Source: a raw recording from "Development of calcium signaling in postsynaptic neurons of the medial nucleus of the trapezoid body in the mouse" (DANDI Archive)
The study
The medial nucleus of the trapezoid body (MNTB) is an auditory brainstem relay of glycinergic neurons, each driven by a giant glutamatergic synapse, the calyx of Held. The authors image calcium in slices from mice aged one day to three weeks, spanning hearing onset at about day 12, during receptor agonists or electrical stimulation, to ask how receptor-mediated calcium signalling changes with age.

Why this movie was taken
It is one of many recordings, not chosen for what it shows. MNTB in a slice from a male mouse, postnatal day 21; NMDA (agonist of NMDA-type glutamate receptors) is applied, but times and doses are not stored. Widefield GCaMP brightens as calcium rises. Left: fluorescence, not bleach-corrected. Right: dF/F against the first 40 s, roughly bleach-corrected by region (dark grey no change, black -9.3%, white +27.8%); background is not subtracted. Every second raw frame is shown: 100 frames, 0 to 594.8 s, about 6 s apart, so faster events may be missed. Pixels binned 4x4; right panel smoothed; no motion correction. Paired light and dark edges suggest movement, slowly darkening cells may be bleaching, and bands or uniform shifts may be optical. Scale not recorded; orientation may be rotated or mirrored.

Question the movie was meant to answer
Does calcium change in MNTB neurons at this age when NMDA is applied, and if so when, where and in which cells?

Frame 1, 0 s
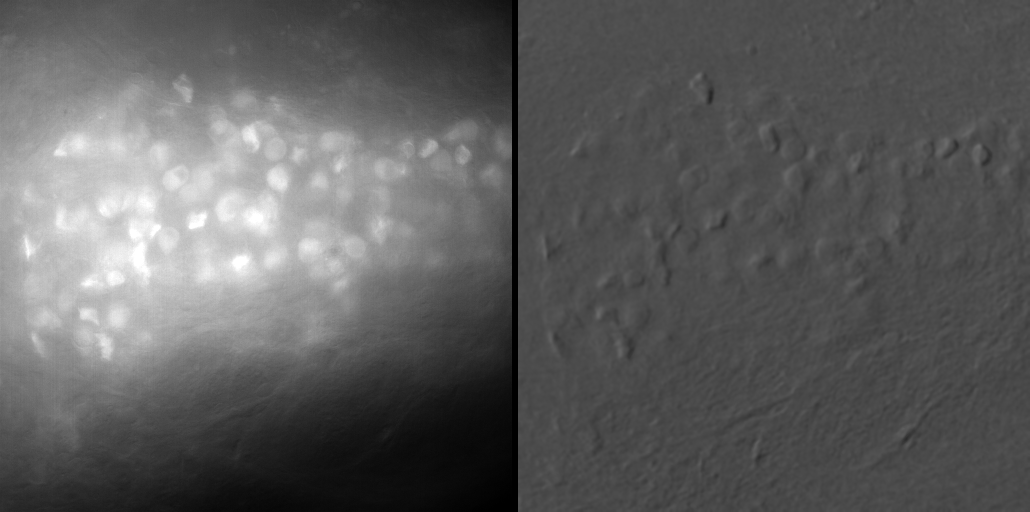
The MNTB's principal neurons lie here as a band of rounded, closely spaced cell bodies crossing the slice, bordered by tissue with fibre-like streaks and few labelled cells. In the intact brainstem, each one is driven by a calyx of Held, whose glutamate opens mainly fast AMPA receptors, and the neuron relays the spike as precisely timed glycinergic inhibition. NMDA receptors add a slower, calcium-permeable current, and magnesium blocks them near rest. Work on this synapse reports that MNTB neurons still use NMDA receptors after hearing onset, by then mainly GluN2A/GluN2C (PMC5541344), and GluN2C-containing receptors are less sensitive to magnesium (PMC6527682). At postnatal day 21 the question is whether enough functional receptors remain for bath NMDA to raise somatic calcium, either directly or through depolarization that opens voltage-gated channels.

The neurons now appear to be at baseline: dF/F is nearly uniform, and the paired light and dark edges on somata and fibres indicate slight tissue displacement rather than calcium entry. Resting GCaMP brightness differs widely between cells. Some somata show a bright rim around a dimmer centre, as expected when the sensor stays out of the nucleus, while others are compact, angular and very bright. Those may express more sensor, or be calcium-loaded, damaged cells that would respond poorly; one frame cannot tell. Blurred glow between somata probably comes from deeper cells and neuropil.

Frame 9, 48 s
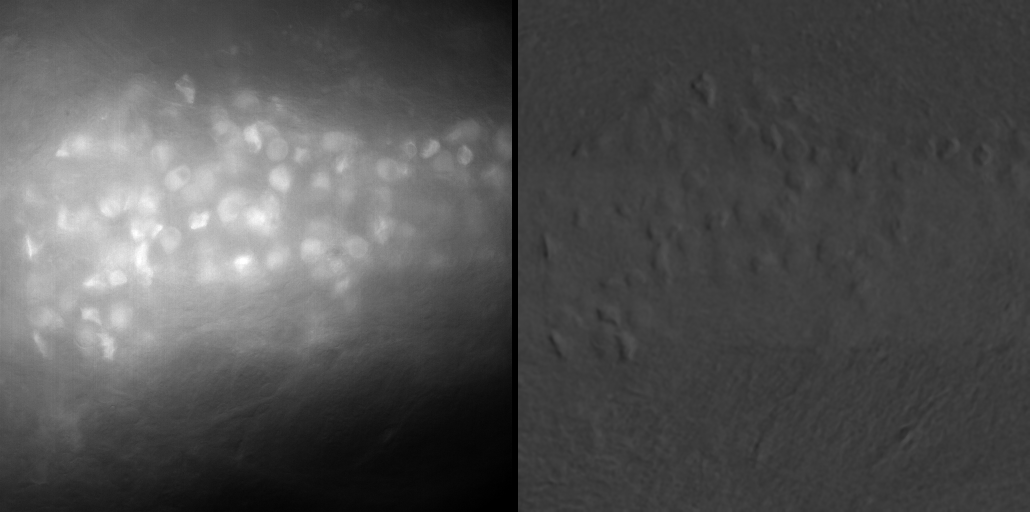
The MNTB neurons stay at resting calcium through these first 48 s: no soma departs from the slow fade that cells and tissue share, so nothing here looks like an NMDA response. The paired edges on cell bodies fade to almost nothing near 18 s and then return with light and dark sides largely swapped. The slice is therefore drifting slowly through its average baseline position, and cells and unlabelled fibres shift together. A brief brightening at 6 s is optical: it spares a straight central band of the field, whatever tissue lies there, and grows towards both outer edges, crossing neurons at the nucleus's border as well as cell-poor tissue.

The quiet also means that no large, slow spontaneous calcium events appear in these cells, although sparse firing could be missed at this sampling and by a slow sensor. That would fit mature principal neurons, whose strong low-voltage-activated potassium currents are known to limit repetitive firing. Whether NMDA has reached the tissue yet cannot be told.

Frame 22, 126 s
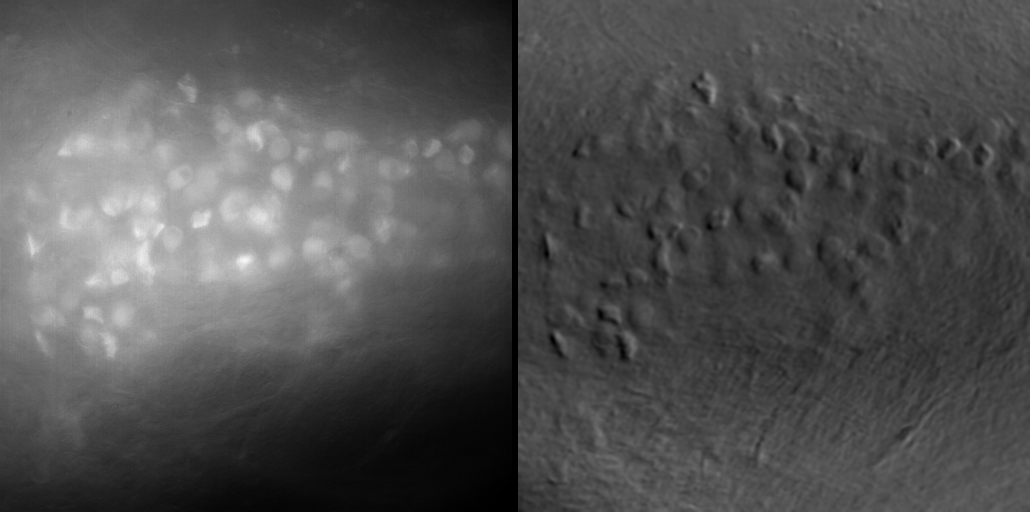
The MNTB neurons still show no convincing rise in calcium up to 126 s. The light and dark edges on somata and fibres strengthen steadily while keeping the same orientation, and labelled cells shift together by a small fraction of a soma width. The slice has therefore moved further from its baseline position. Such drift could come from swelling, perfusion or mechanical settling, so it does not show that drug has arrived.

The one possible exception is a pale, rounded soma at the nucleus's edge, which looks faintly lighter across its whole disc from about 84 s. Its neighbours do not follow, and a slight focus change could do the same, so it remains only a candidate. The cell-poor tissue on both sides brightens at 60, 84 and 126 s but is dark again in between, which supports the optical reading of the 6 s flash. Either NMDA has not yet reached these neurons, or magnesium block and low receptor number are keeping calcium entry below detection.

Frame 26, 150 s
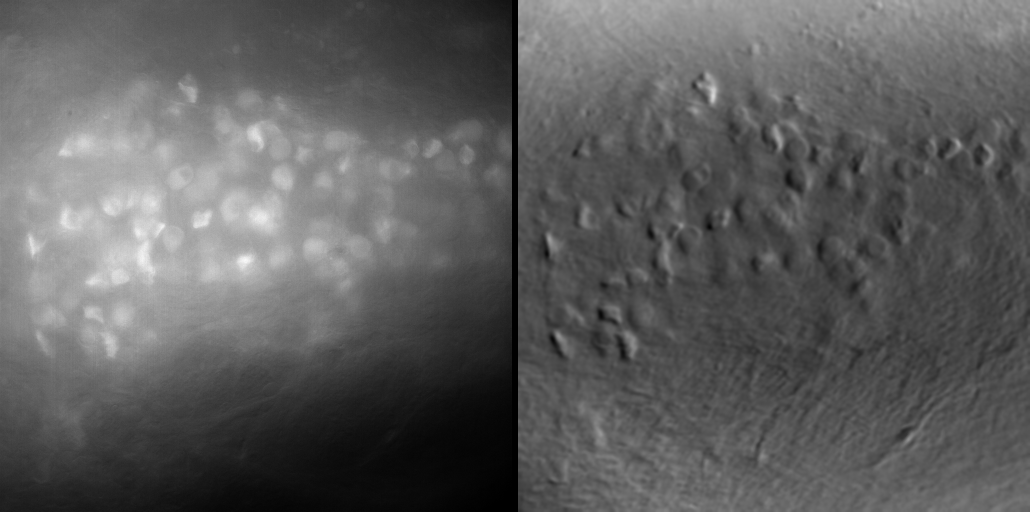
The MNTB begins to take up calcium by 150 s. From 144 s fluorescence stops fading, and by 150 s nearly all somata sit a few percent above their earlier bleaching trend, most at the broad, densely labelled end and along the adjoining border and least towards the tapering end. Two cells lead: an angular cell on that border, and a crescent-shaped one nearby, lighten across more of their area than at 144 s, while drift edges still dominate the look of most rounded somata. NMDA receptor current could be reaching the most exposed side of the slice first, as agonist washes in.

The cell-poor tissue along the same border also brightens, building from about 138 s and strongest at 150 s, with little change on the opposite side. Earlier flashes brightened both sides and left the central band alone; this one is lopsided and accompanied by a small rise among the neurons. Part could still be optical, and neuropil, glia or light scattered from nearby neurons could contribute. The earlier pale soma does not stand out. Whether the rise persists and spreads will decide.

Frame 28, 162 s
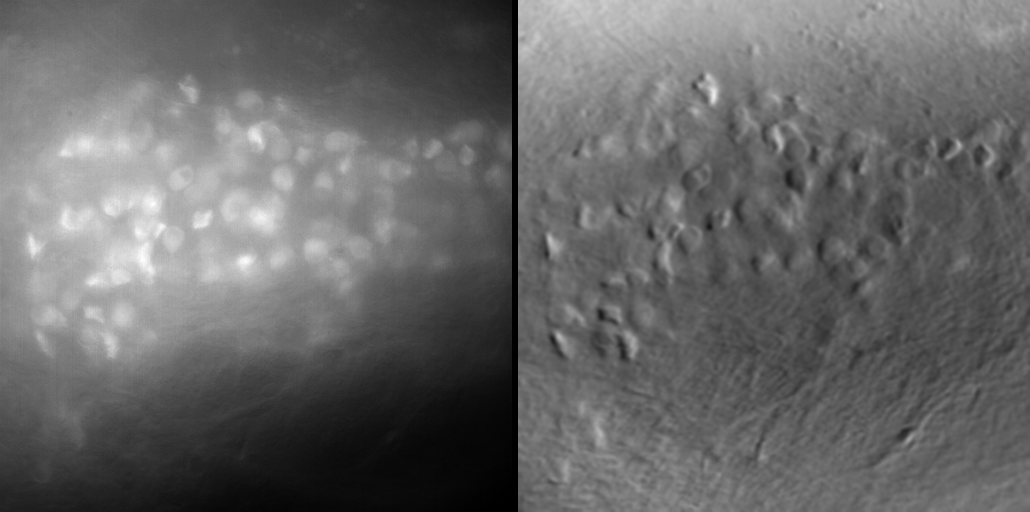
Calcium is now rising across the MNTB as a graded wave, the most convincing sign so far of a response. Somata at the broad end have gained about 12% over their bleaching trend by 162 s, those at the tapering end about half as much, and the glow between them climbs too. Several soft, soma-sized patches lighten beyond their surroundings through 156 and 162 s: one beside a cluster of bright somata inside the nucleus, others near its border and among the central cells. They brighten as whole discs without a dark partner edge, so drift alone explains them poorly. They also keep rising at 156 s, when the outer cell-poor tissue dims before brightening again, so the optical flicker does not account for them.

Their blur suggests somata below the focal plane, perhaps healthier than the sharply focused surface cells, whose own rise is partly hidden by movement edges. The border cells flagged at 150 s have risen further and remain among the leaders. An end-to-end sequence fits NMDA washing across the tissue, with differences in receptor number or magnesium block added on top, but the drug's arrival time is unknown. A focus change could alter single cells, yet it would redistribute light rather than brighten the whole nucleus.

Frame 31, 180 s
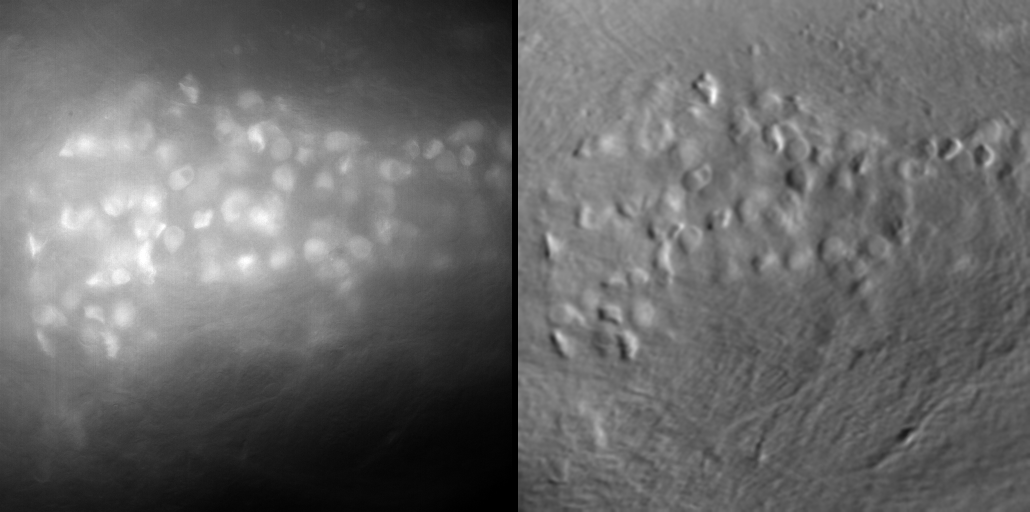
The MNTB as a whole is now raising calcium, so this is a nucleus-wide response rather than a few scattered candidates. Every tracked soma lies at least 5% above its bleaching trend by 180 s, typically about 15%, and more at the broad end than at the tapering end. Roughly a third of them also outpace the tissue immediately around them: the soft patches seen at 162 s, and rounded somata including one among the cells at the end and several along one border. These lighten as whole discs and look brighter in raw fluorescence too. Between 174 and 180 s the outer cell-poor tissue dims while the somata hold or gain, which separates them from the optical flicker.

Some responders are clearly outlined, so the response is not confined to deep, blurred cells. Angular, very bright cells rise as well, but hardly more than the glow around them, so scattered light could supply their gain; movement edges mask several ring-like somata. The ramp fits agonist building up in the tissue, with NMDA receptor current, and probably voltage-gated channels, outpacing calcium extrusion. Because the gain is uneven and travels from one end, a change in lamp output explains it poorly.

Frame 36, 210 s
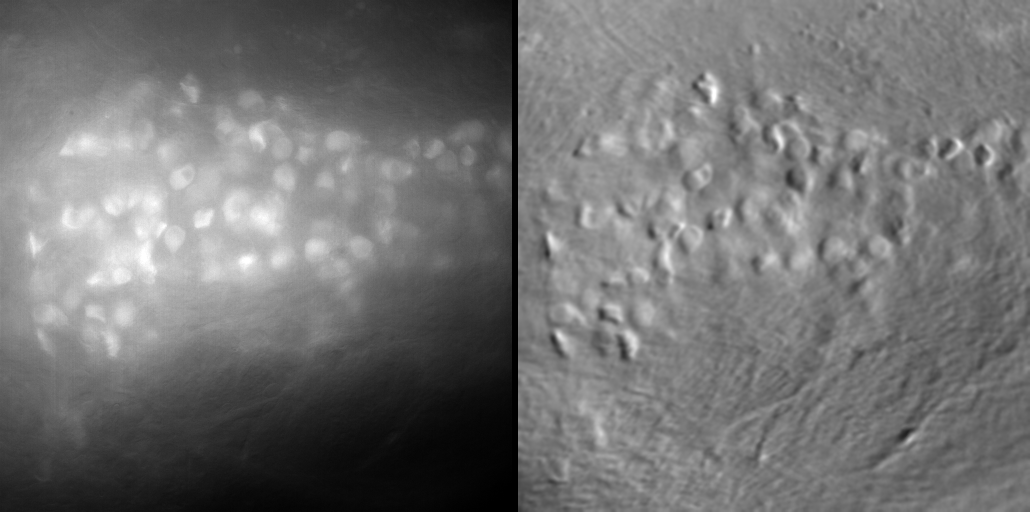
The MNTB response is deepening mainly at its later-starting parts: the broad end has nearly levelled off since about 190 s, while the middle and the tapering end keep climbing towards it. Raw fluorescence of the nucleus is about 8% higher at 210 s than at 132 s, although bleaching had been removing about 9% per 100 s, so typical somata now stand some 18% above their fading trend. The local gain is most obvious in rounded somata along one border. One that showed mainly a pale rim at 180 s is a lighter disc by 210 s, and its neighbours also strengthen. A bright responder in the cluster at the nucleus's end gains no more, so the cells do not share one time course.

The gradual rise without a sharp peak suggests calcium entry still slightly exceeds extrusion where NMDA arrives later and balances it where it arrived first; depolarization that relieves magnesium block would help sustain both. The tissue between somata and just outside that border also lightens. Dendrites or neuropil could contribute, as could light scattered from deeper neurons. Very bright angular cells share the general rise without exceeding their surroundings.

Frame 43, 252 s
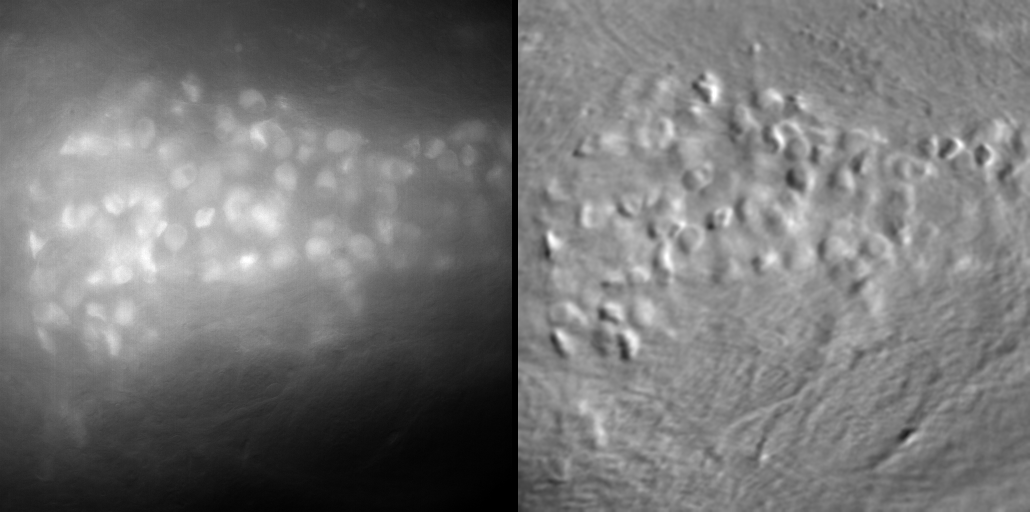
The MNTB response is reaching a plateau: the broad end holds its gain, the tapering end has almost caught up, and somata lie roughly 15 to 24% above their earlier bleaching trend by 252 s. Individual cells now move differently against that background. Along the nucleus's border, a rounded soma that was a pale disc at 210 and 216 s dims in its centre from about 222 s, leaving mostly a rim, and a neighbour also loses its excess over the tissue around it. Over the same period, a soft wedge just outside that border lightens steadily, and faint patches appear in the sparsely labelled stretch beside it. Cells at the nucleus's end hold roughly steady.

A level signal implies that entry and extrusion have come close to balance, with lasting agonist the simplest reason. The local declines could reflect calcium-dependent inactivation of NMDA receptors, with pumps and exchangers overtaking entry; whether washout has begun is unknown. The late risers may be deeper somata or dendrites reached more slowly by the drug. However, several ring-like somata have also lost sharpness in raw fluorescence, so a focus shift could dim surface cells and bring up deeper ones. I would therefore not call the single-cell declines recovery yet.

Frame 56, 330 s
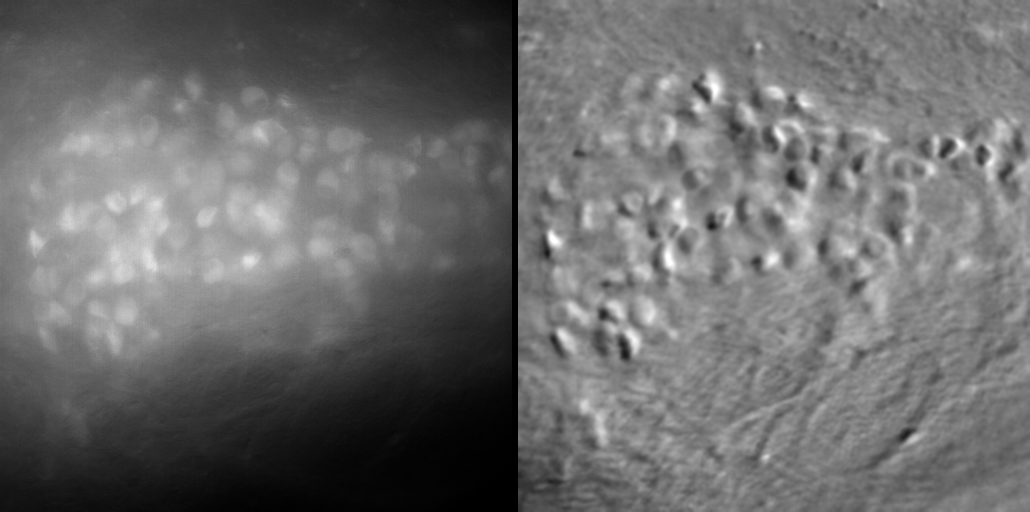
The MNTB neurons show no new wave of calcium entry from 252 to 330 s; the general elevation begins to ebb while individual cells diverge. Raw fluorescence now falls about 14% per 100 s in somata, fibre tissue and the tapering end alike, against about 9% before the response. If bleaching kept its first pace, typical somata have slipped from about 20% to 13% above trend, which could be slow calcium clearance or receptor desensitization; faster bleaching or an optical loss would look the same.

In the middle of the nucleus and along its border, several rounded somata turn into dark discs, including one that was pale at 252 s. Recovery alone explains this poorly, because several discs go below baseline, and resting GCaMP usually leaves little room for that. In raw fluorescence, some ring-like somata blur into their surroundings while others gain clearer outlines, so different cells are coming into focus, and the slice keeps drifting. NMDA-driven sodium, chloride and water entry can swell neurons, and might move the tissue and dilute the sensor, but swelling is not shown here.

The rounded soma at the nucleus's end stays light but only keeps pace with its surroundings, and the wedge outside the border persists. Single pale or dark discs are therefore weak evidence by now; the nucleus-wide level is the better guide to calcium.

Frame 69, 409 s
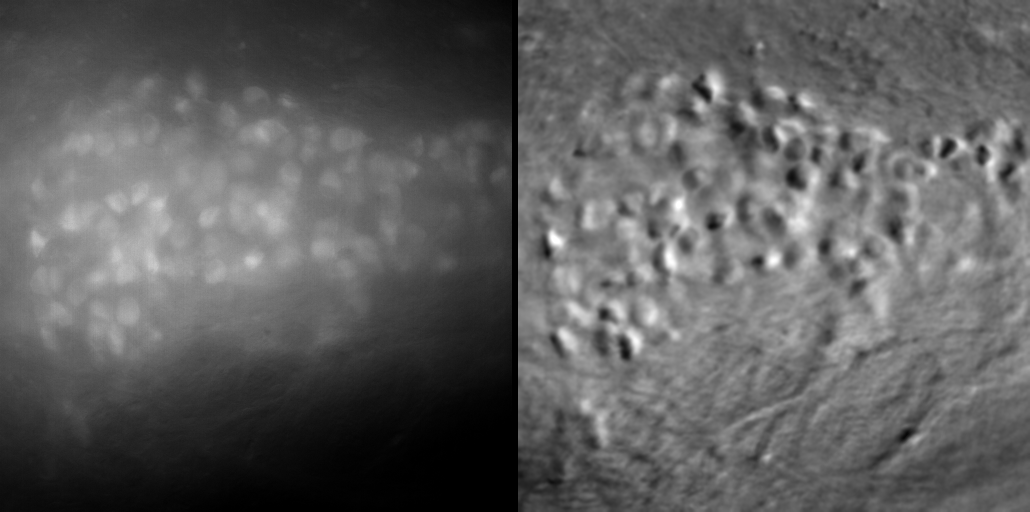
The MNTB response ebbs slowly, with no new wave of calcium entry from 330 to 409 s. In corrected fluorescence the nucleus stays close to 11% above baseline until about 400 s and then starts to slip; judged against the first bleaching rate, it has been sinking throughout. The two readings differ only in how fast the sensor is assumed to bleach. They allow a near-balance of entry and extrusion, as with lasting agonist or slow washout, or a gradual clearance.

Single cells mostly follow this shared course. The rounded soma at the nucleus's end stays lighter across its disc but gains nothing, and the wedge outside the border persists. A few soft somata near that end, and tissue between cells in mid-nucleus, look slightly lighter. One compact, very bright soma in mid-nucleus dims clearly in raw fluorescence and becomes a darker disc, but its loss of about 13% is what the typical cell loses over this interval, so it does not single that neuron out as losing calcium or sensor. Outer cell-poor tissue darkens at 385 and 409 s but less at 397 s, so that is optical flicker rather than physiology.

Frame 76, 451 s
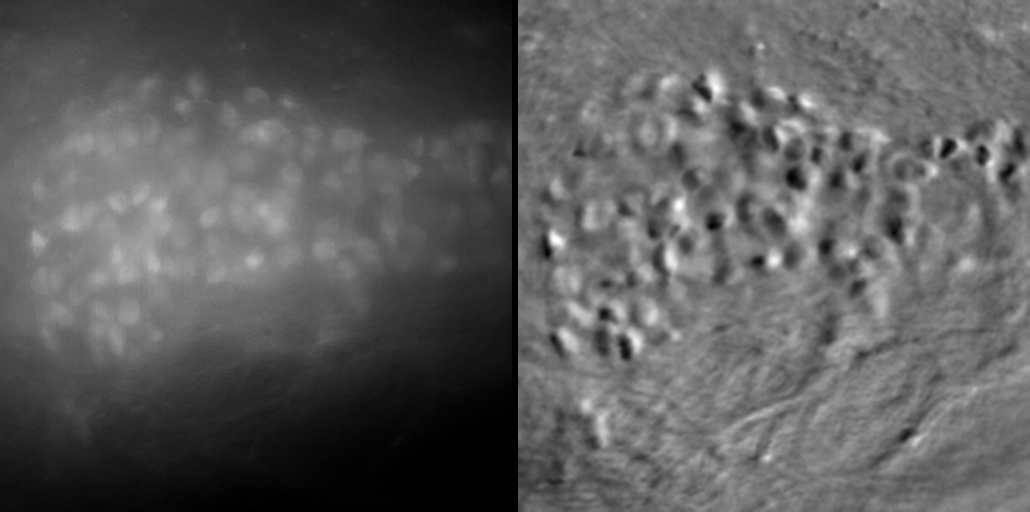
The MNTB signal falls faster and everywhere between 409 and 451 s, the first clear shared decline since the rise. Somata lose about 9% of their fluorescence in 42 s, a rate near 25% per 100 s against 14 to 15% before, and the corrected level of the nucleus drops from about 11% to 8% above baseline. Calcium clearing as NMDA washes out would do this. But the fibre-rich tissue and the sparsely labelled tapering end fall at the same rate, so faster bleaching or falling illumination fits equally well, and neither soma nor neuropil can be singled out as recovering.

No new soma is recruited. The rounded soma at the nucleus's end and the wedge outside the border stay lighter than their surroundings, while the dark discs in mid-nucleus and along the border stay dark or deepen slightly. The flicker of outer cell-poor tissue at 415 and 421 s is separate and brief. Movement edges change little because the displacement is already large, but the slice still drifts, at about the pace of the preceding minutes, and is now roughly 40% of a soma width from its starting position. Persistent pale and dark discs cannot therefore be read as sustained calcium in single cells.

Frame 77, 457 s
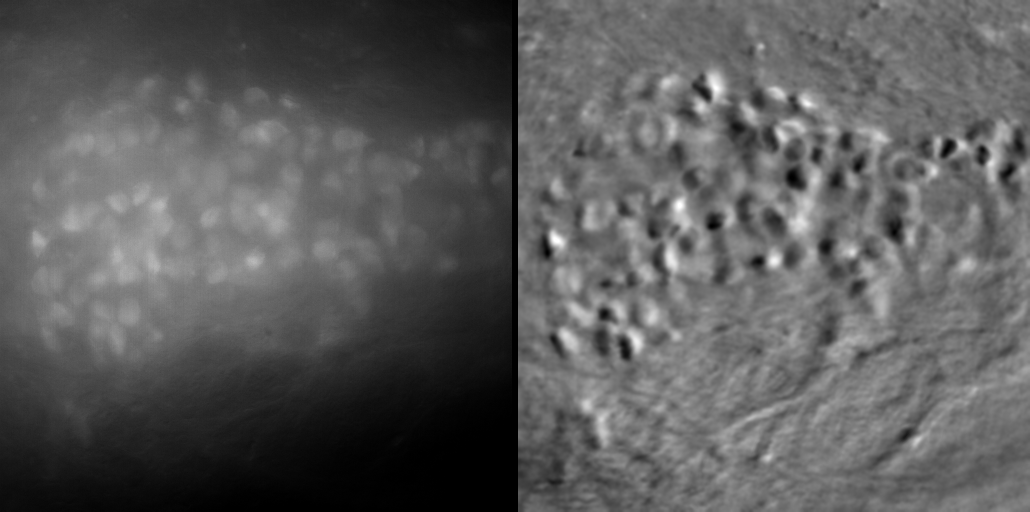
The MNTB neurons did not visibly change their calcium relative to one another between 451 and 457 s. The lighter soma at the nucleus's end, the wedge outside the border and the dark discs all keep their level and outline, and no cell joins or leaves the response. All somata lose between 1 and 2% of their fluorescence, and the fibre-streaked tissue loses as much, which simply continues the shared fade.

A single 6 s step mainly tells us that nothing abrupt is happening: there is no sudden clearance of calcium and no fresh wave of entry. Any NMDA-driven calcium still present is changing slowly at most, and whether the fade is clearance or bleaching remains open.

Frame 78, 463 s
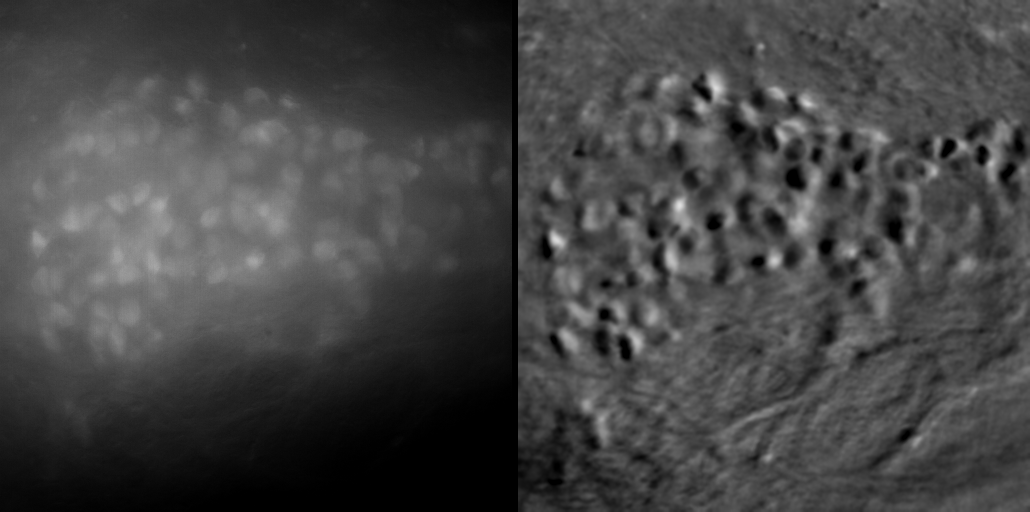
The MNTB neurons show no calcium change of their own between 457 and 463 s, although the picture darkens more abruptly here than anywhere else. Somata, the glow between them and the fibre-streaked tissue all lose close to 10% of their light in one 6 s step, whether or not they contain labelled cells, and the lighter soma, the wedge and the dark discs keep their contrast and outline.

Neurons clearing calcium together would not take cell-poor tissue down by the same fraction in the same instant. Nor is this the earlier flicker, which left a central band unaffected. A drop in illumination or detection is the likely cause, so the fall towards baseline across the nucleus must not be read as washout or recovery. It also matters for what went before: a bleaching correction that treats this step as gradual fading would exaggerate the earlier plateau, though it cannot create the climb seen in raw fluorescence.

